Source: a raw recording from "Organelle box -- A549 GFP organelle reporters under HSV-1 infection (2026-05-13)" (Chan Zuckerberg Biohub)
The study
Live A549 human lung adenocarcinoma cells, each well carrying one GFP-tagged organelle marker, are left uninfected or infected with mCherry-tagged herpes simplex virus 1 (HSV-1) at MOI 3. They are imaged on a spinning-disk confocal every 3 h.

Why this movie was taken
It is one of 15 infected fields (well B5) filmed with the ribosome marker GFP-RPL36; 8 uninfected fields (well A5) are the control. Nobody chose it for what it shows, and fields of one well may overlap. Four panels show one field: top left, GFP-RPL36; top right, label-free phase reconstructed from brightfield; bottom left, the virus's mCherry, which reports infected cells; bottom right, Hoechst (DNA). Eight frames at 0, 3, 6, 9, 12, 15, 18 and 21 h after virus addition; 0.352 µm per pixel. GFP is a maximum projection that may not span the cells' whole depth; the others are single planes. Fluorescence is reduced in size, with gamma 0.7 and fixed contrast, and the brightest parts can saturate. Bleaching, drift and focus were not corrected. Cells can move, divide or detach unseen between frames.

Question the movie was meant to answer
Over 21 h after virus addition, what happens, if anything, to the ribosome marker, viral mCherry, nuclei and cell shape, and does it differ between cells?

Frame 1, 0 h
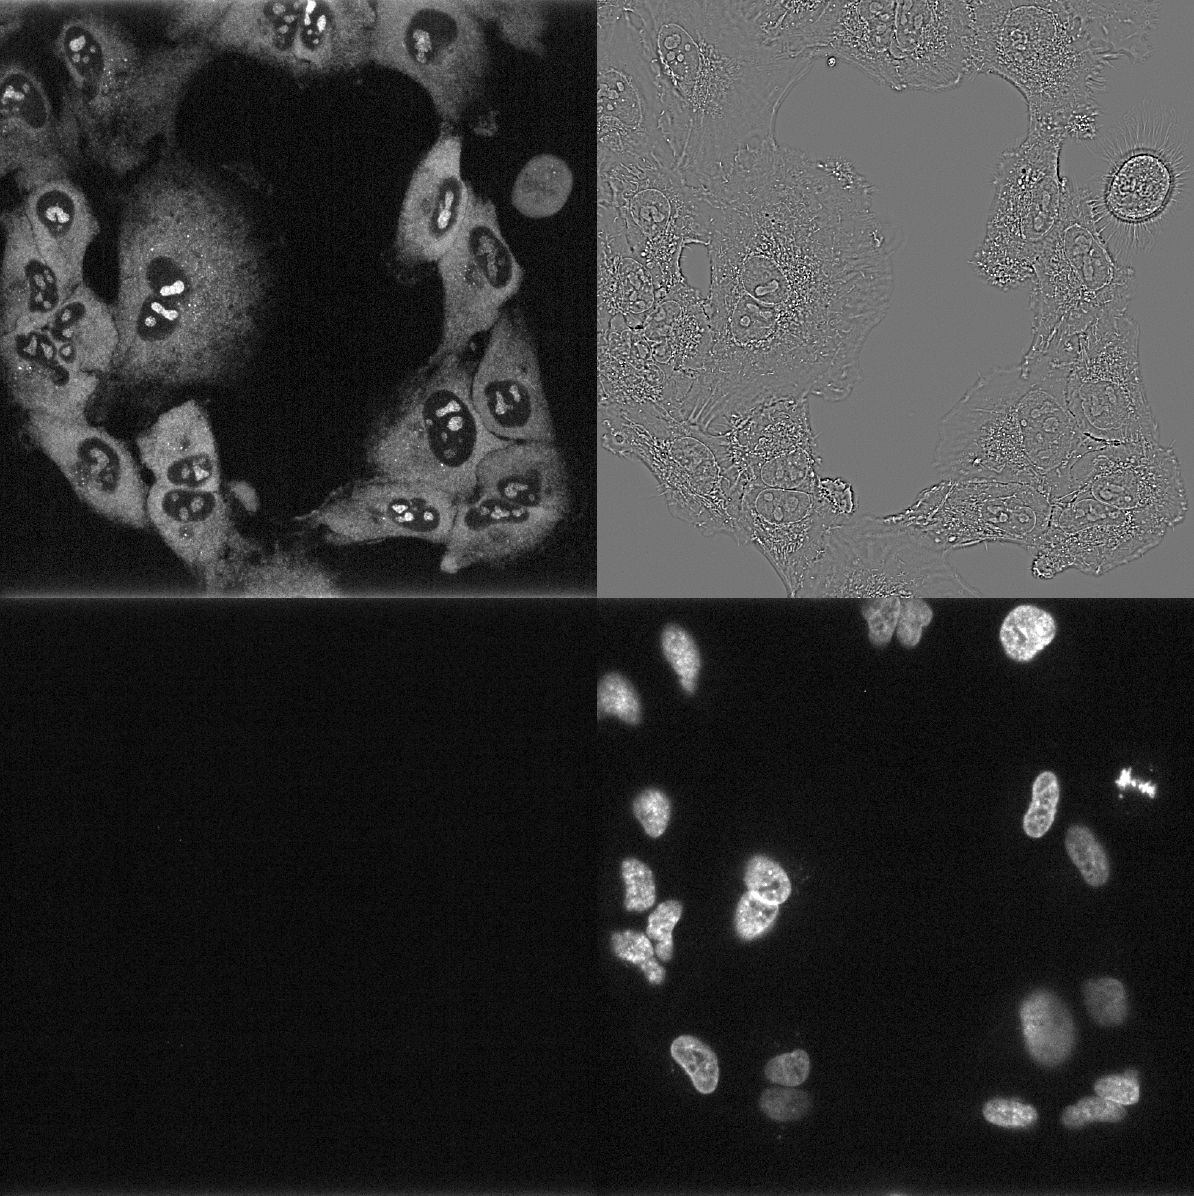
These A549 cells are making ribosomes at the start of the experiment, and GFP-RPL36 marks both ends of that route. RPL36 is a large-subunit protein: it is made in the cytoplasm, imported into the nucleus, assembled with rRNA in nucleoli, and exported in pre-60S subunits. The marker accordingly fills the cytoplasm and concentrates in nucleoli, leaving the nucleoplasm dark. Nucleolar number, shape and brightness already vary between cells, so each cell must be compared with itself.

HSV-1 replicates its DNA in the nucleus but depends on host ribosomes for its proteins. In other work it builds replication compartments that push chromatin aside and alter nucleoli, while it shuts off host gene expression. The experiment asks whether such changes appear here, and in which cells.

For now, no cell shows viral mCherry above background, as expected before viral genes are expressed; this does not tell us which cells virus has reached. Most cells are flat and spread in an open, gapped sheet, with smooth interphase nuclei; one very large cell appears to have two touching nuclei. One cell is in mitosis: it has rounded up on retraction fibres, its chromosomes are condensed into an irregular, very bright Hoechst figure, and its GFP-RPL36 is diffuse because nucleoli disassemble at division.

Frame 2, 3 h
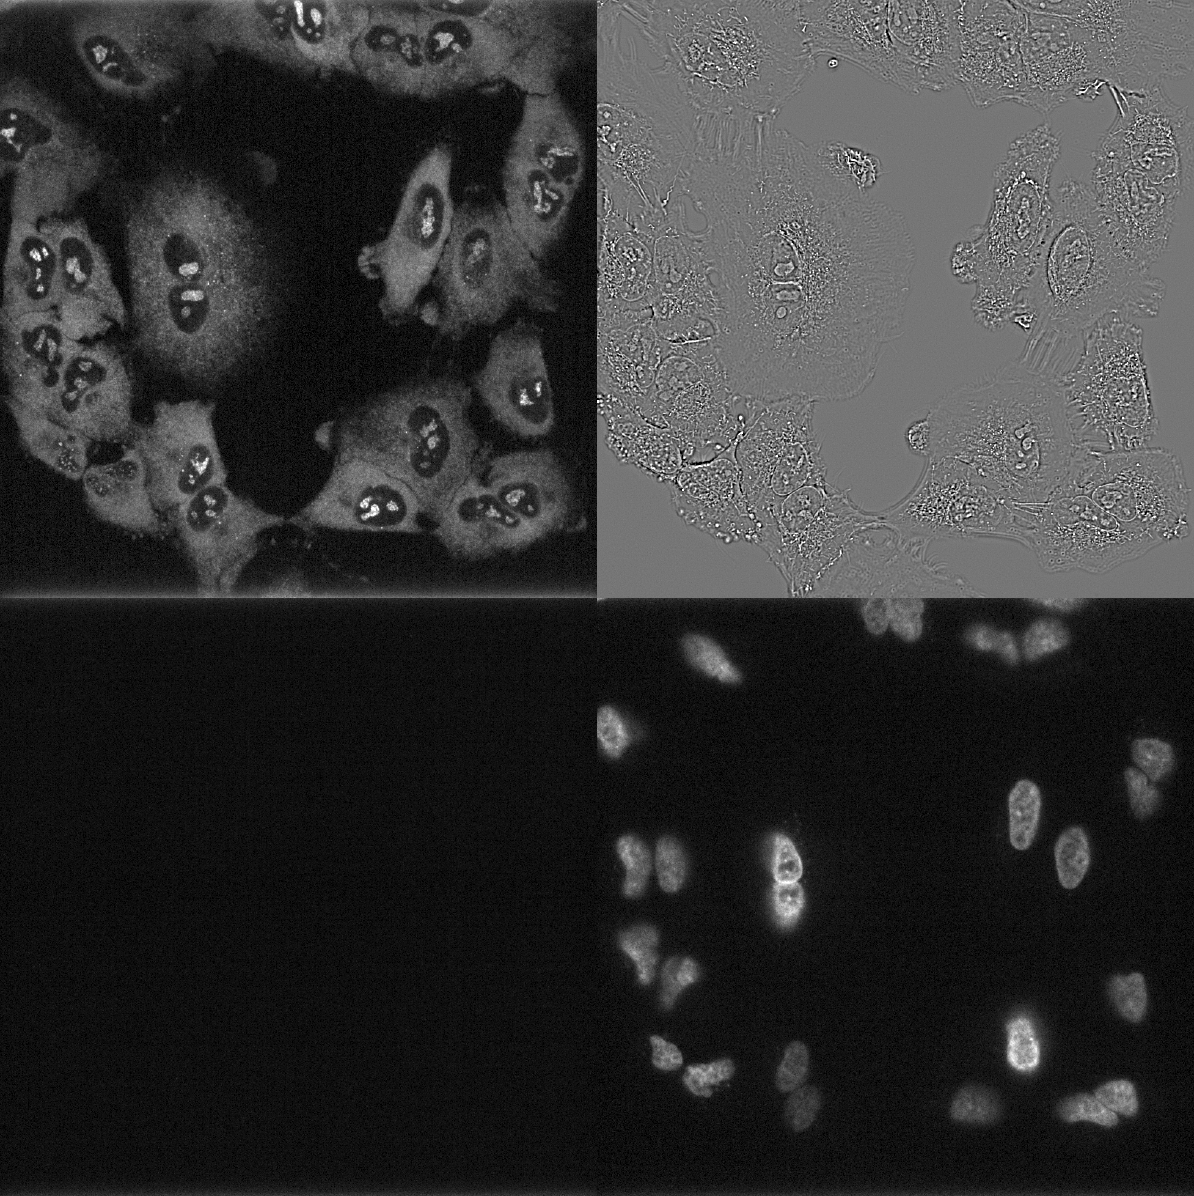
The cells are still cycling and moving, with no viral gene expression detectable: mCherry stays at background everywhere. Three hours is early for this reporter, so cells could already carry virus.

The rounded mitotic cell has very probably finished dividing. Near its place, two adjacent nuclei now lie in spread cytoplasm, and GFP-RPL36 is back in distinct nucleoli, so ribosome assembly has probably resumed there. Two more divisions probably fell between frames. At the upper edge, a large, Hoechst-bright nucleus has been replaced by two smaller, dimmer ones with well-formed nucleoli. At the lower left, another has been replaced by a pair whose GFP-RPL36 sits in small specks, with little of the usual dark nucleoplasm. That fits nuclei just leaving mitosis, while nucleoli reassemble.

The large cell keeps two touching nuclei, supporting the binucleate reading. Elsewhere nucleoli shift in shape and brightness without a common direction, and single-plane Hoechst differences partly reflect focus, so neither indicates infection.

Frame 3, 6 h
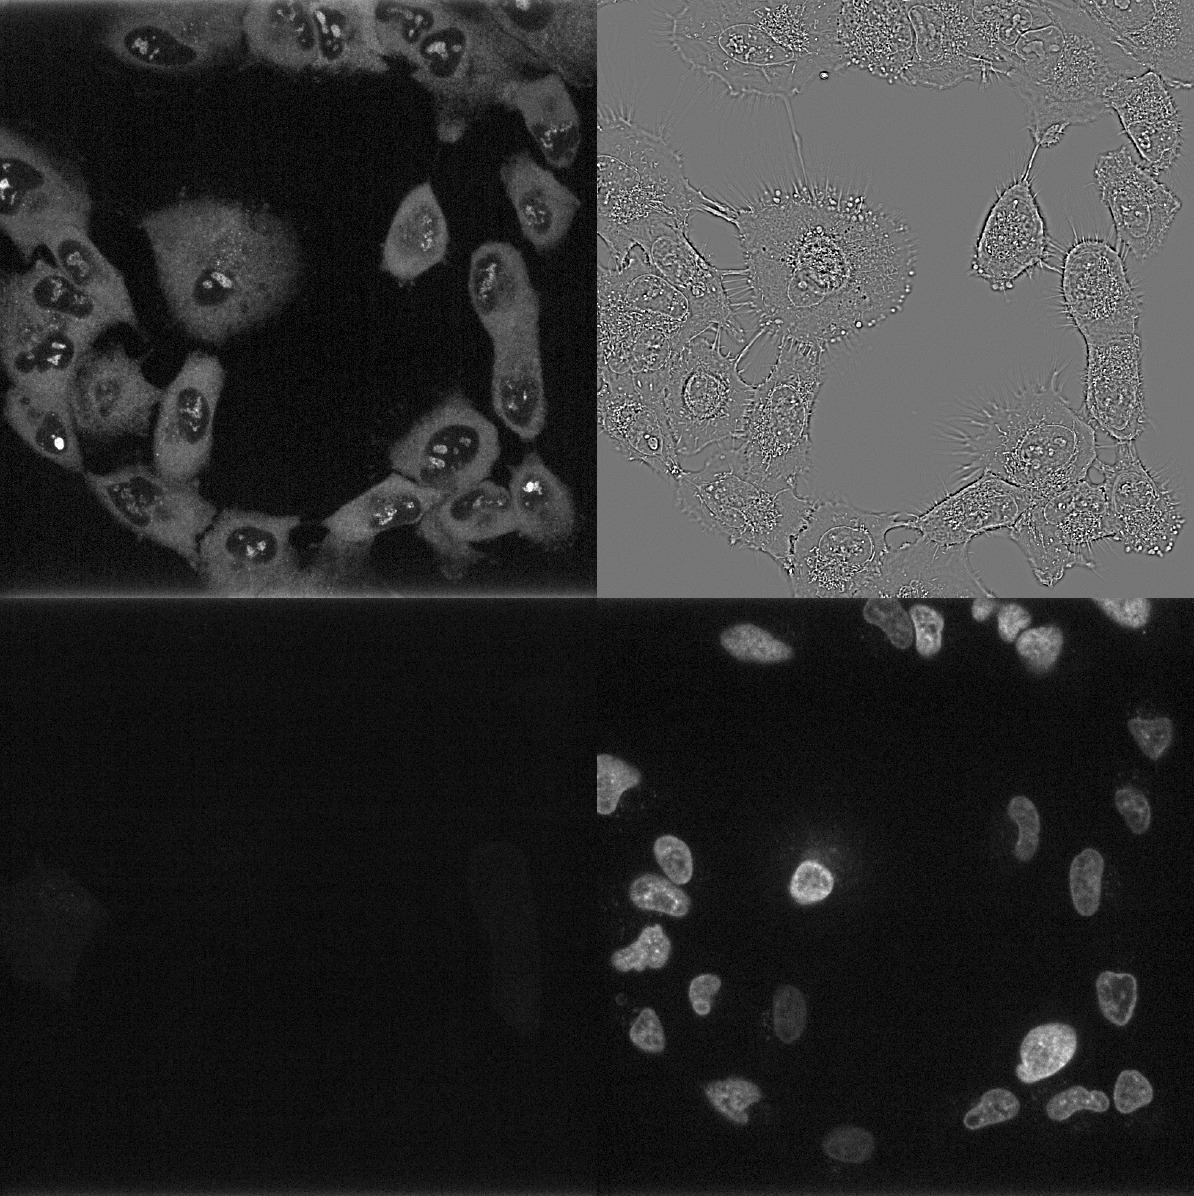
Viral genes are now being expressed: faint mCherry fills a patch of adjoining cells at the left edge and two elongated cells on the right that now lie end to end, where a gap separated them at 3 h. All others remain at background, so the timing differs between cells, probably because of differences in virus dose or cell state.

The lower nucleus of the right-hand pair now has Hoechst concentrated at its rim around a darker interior. That would fit early viral replication compartments pushing chromatin outward, but its partner stays more even, and sharper focus contributes. GFP-RPL36 still marks nucleoli in both, so ribosome assembly sites persist.

Cells have also pulled in their edges. The very large cell has shrunk, leaving spiky retraction fibres and a long tether to its neighbour, and several mCherry-negative cells have narrowed too. Uninfected cells spread over more of the field in this interval, and their cytoplasmic GFP-RPL36 holds steady while here it falls by about a quarter. Contraction and dimming therefore probably reflect infection running ahead of the reporter in most cells. The large cell now shows only one clear nucleus; its second may lie above or below it.

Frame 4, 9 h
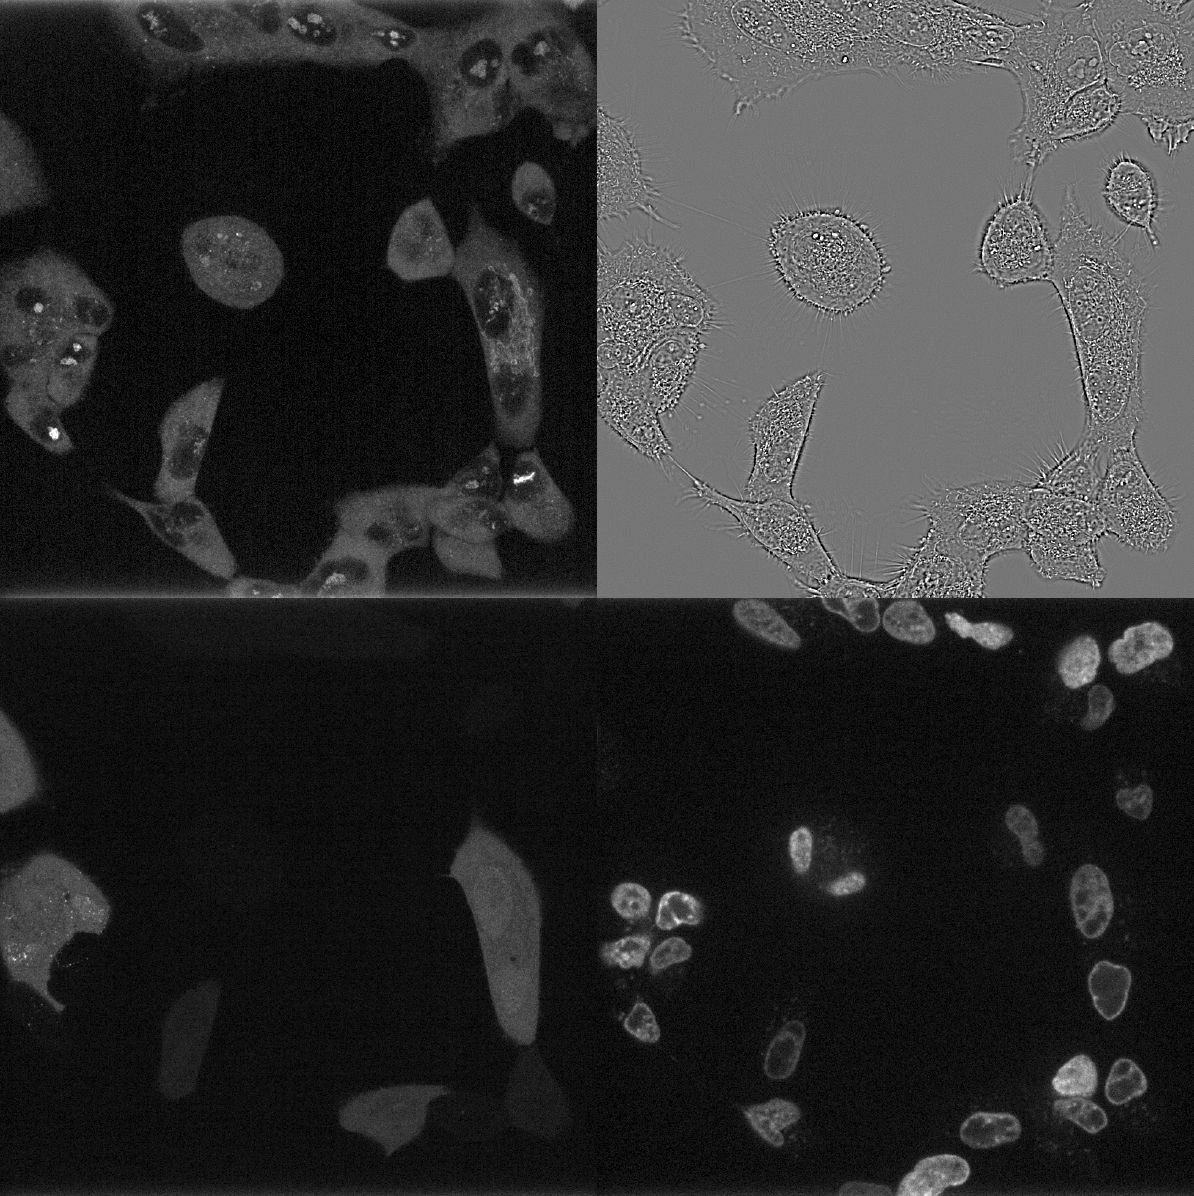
Viral gene expression has accelerated and spread: mCherry is now strong in the left patch, the right-hand pair and one more cell at the left edge, while a lower cell that was negative has become bright. Others are only beginning, such as the narrow lower-left cell, and several remain near background.

The pair has very probably fused. These were two separate cells at 3 h; now they have one outline, and mCherry is equal from end to end. The left patch likewise fills evenly around three nuclei, but stops sharply at a negative cell in its notch.

Chromatin is being displaced where the virus is expressed. The pair's lower nucleus is a thin Hoechst rim around an emptied interior, its partner has dark pockets, and several other positive cells show rims, which strengthens the replication-compartment reading over focus alone. Nucleoli change unequally: the pair's lower nucleus has lost its bright GFP-RPL36, while some left-patch nuclei keep compact spots.

Contraction is now general, including mCherry-negative cells, and cytoplasmic GFP-RPL36 is about half its starting level; uninfected cells show neither. The very large cell has rounded up, losing its tether. Its two small, separated nuclei are probably its original two reappearing.

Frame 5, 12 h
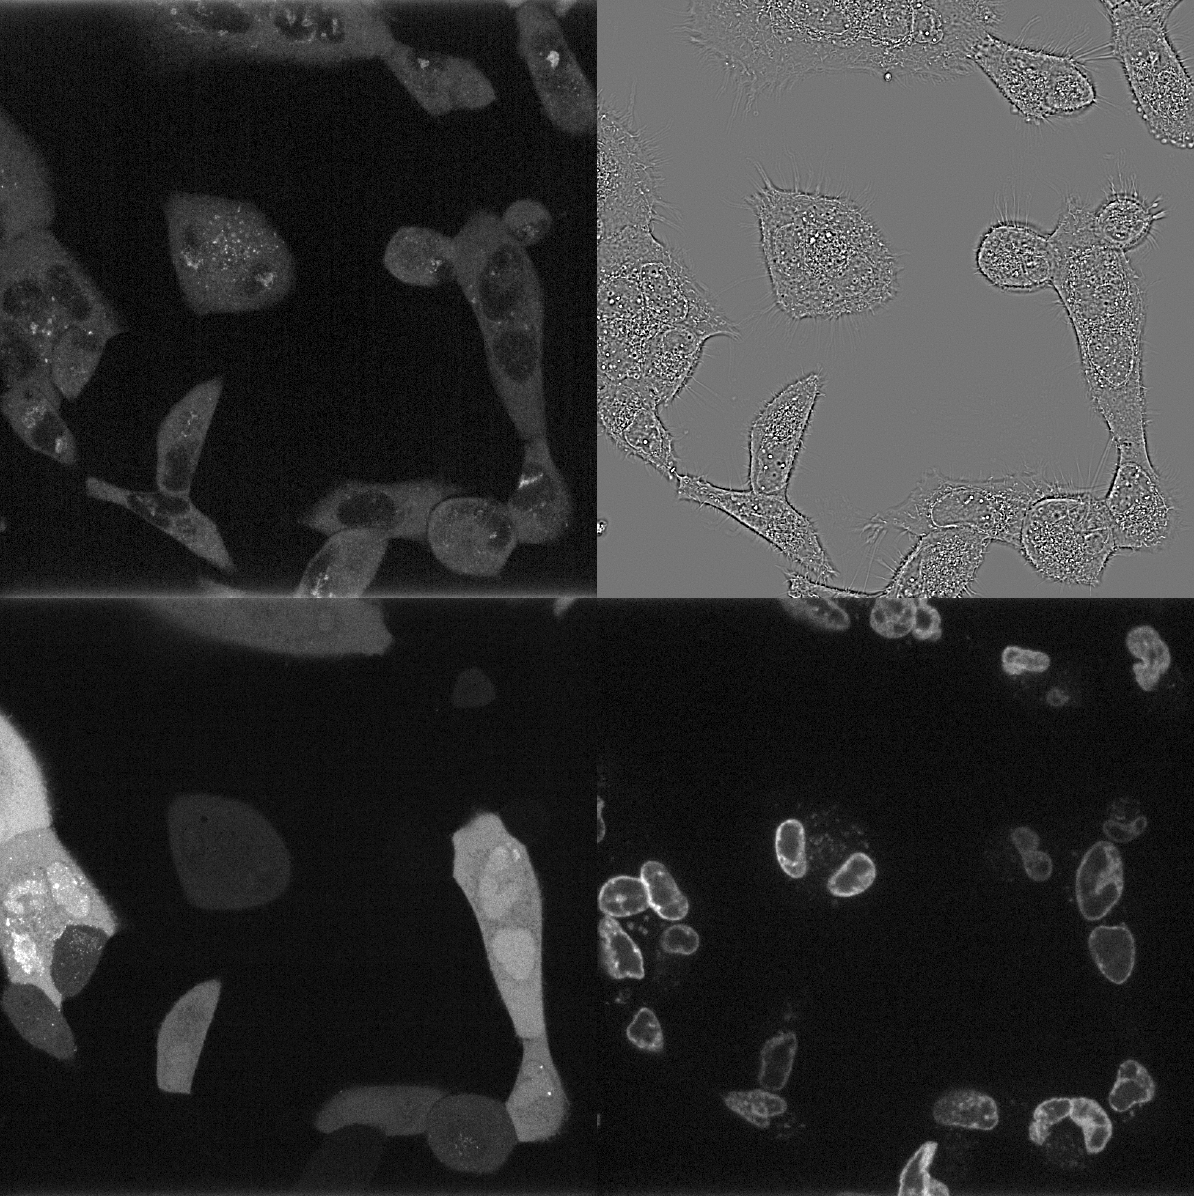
The virus is reaching high expression in the earliest cells while late starters switch on. mCherry has risen strongly in the left patch and the right-hand pair. It is about a third brighter in the pair's nuclei than around them, much as at 9 h, so some viral product is probably held at the replication sites. It now fills the cell below the pair, has climbed to a moderate, even level across the several nuclei of the upper sheet, and is faint in the very large cell. The lower cell that switched on by 9 h has not risen at all, so early onset does not guarantee high expression. Two left-patch cells stay about four times dimmer than their bright neighbour, so those borders still separate their cytoplasm.

Chromatin is now confined to rims in most strongly positive nuclei, consistent with expanding replication compartments. Both pair nuclei and several left-patch nuclei have lost bright nucleolar GFP-RPL36, yet the strongly positive cell below keeps a bright streak, so nucleolar loss does not simply follow mCherry level.

The very large cell has spread again with both nuclei in one cytoplasm, favouring binucleate over newly divided. Near the bottom, a rounded cell holds a horseshoe of touching nuclei where two nucleated cells lay; fusion or overlap could explain it.

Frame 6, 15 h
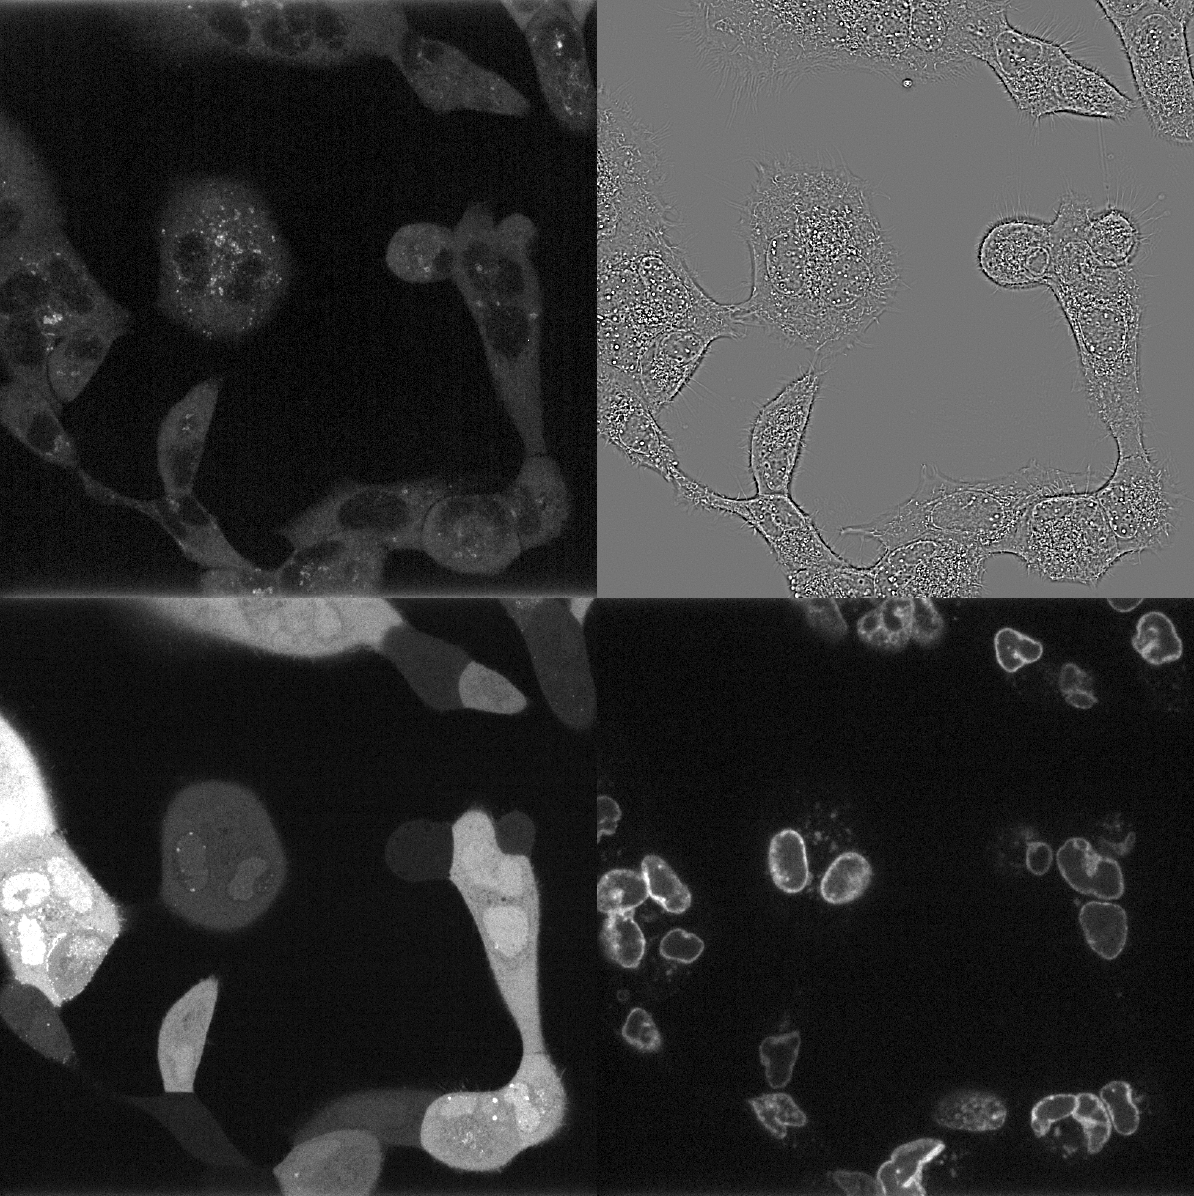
Infection is now catching up in the late starters, but not in all of them. mCherry has climbed steeply in the upper sheet and in the rounded cell with the horseshoe of nuclei, while the left patch is near saturation, with viral product concentrated in its nuclei. The lower cell that switched on by 9 h and a dim cell at the foot of the left patch have stopped rising.

Sharp steps in mCherry still separate some touching cells, such as the pair at the upper right, whereas the left patch and the upper sheet each fill evenly around several nuclei, as fused cells would. The rounded cell now matches its bright neighbour, having been nearly three times dimmer; a left-patch cell makes a similar jump towards the patch. Fusion could explain both, but GFP-RPL36 still outlines their borders, so their own expression is equally plausible.

The very large cell's mCherry roughly doubles but stays low, and it now collects in both nuclei, with bright dots at their edges. Its nucleolar GFP-RPL36 has gone, leaving dark nuclei among cytoplasmic specks. The bright streak below the pair has also disappeared. Nucleolar disruption therefore seems delayed rather than avoided in that cell, and it can occur while mCherry is still low. What the specks are is unclear. Infected cells remain attached, with no obvious lysis.

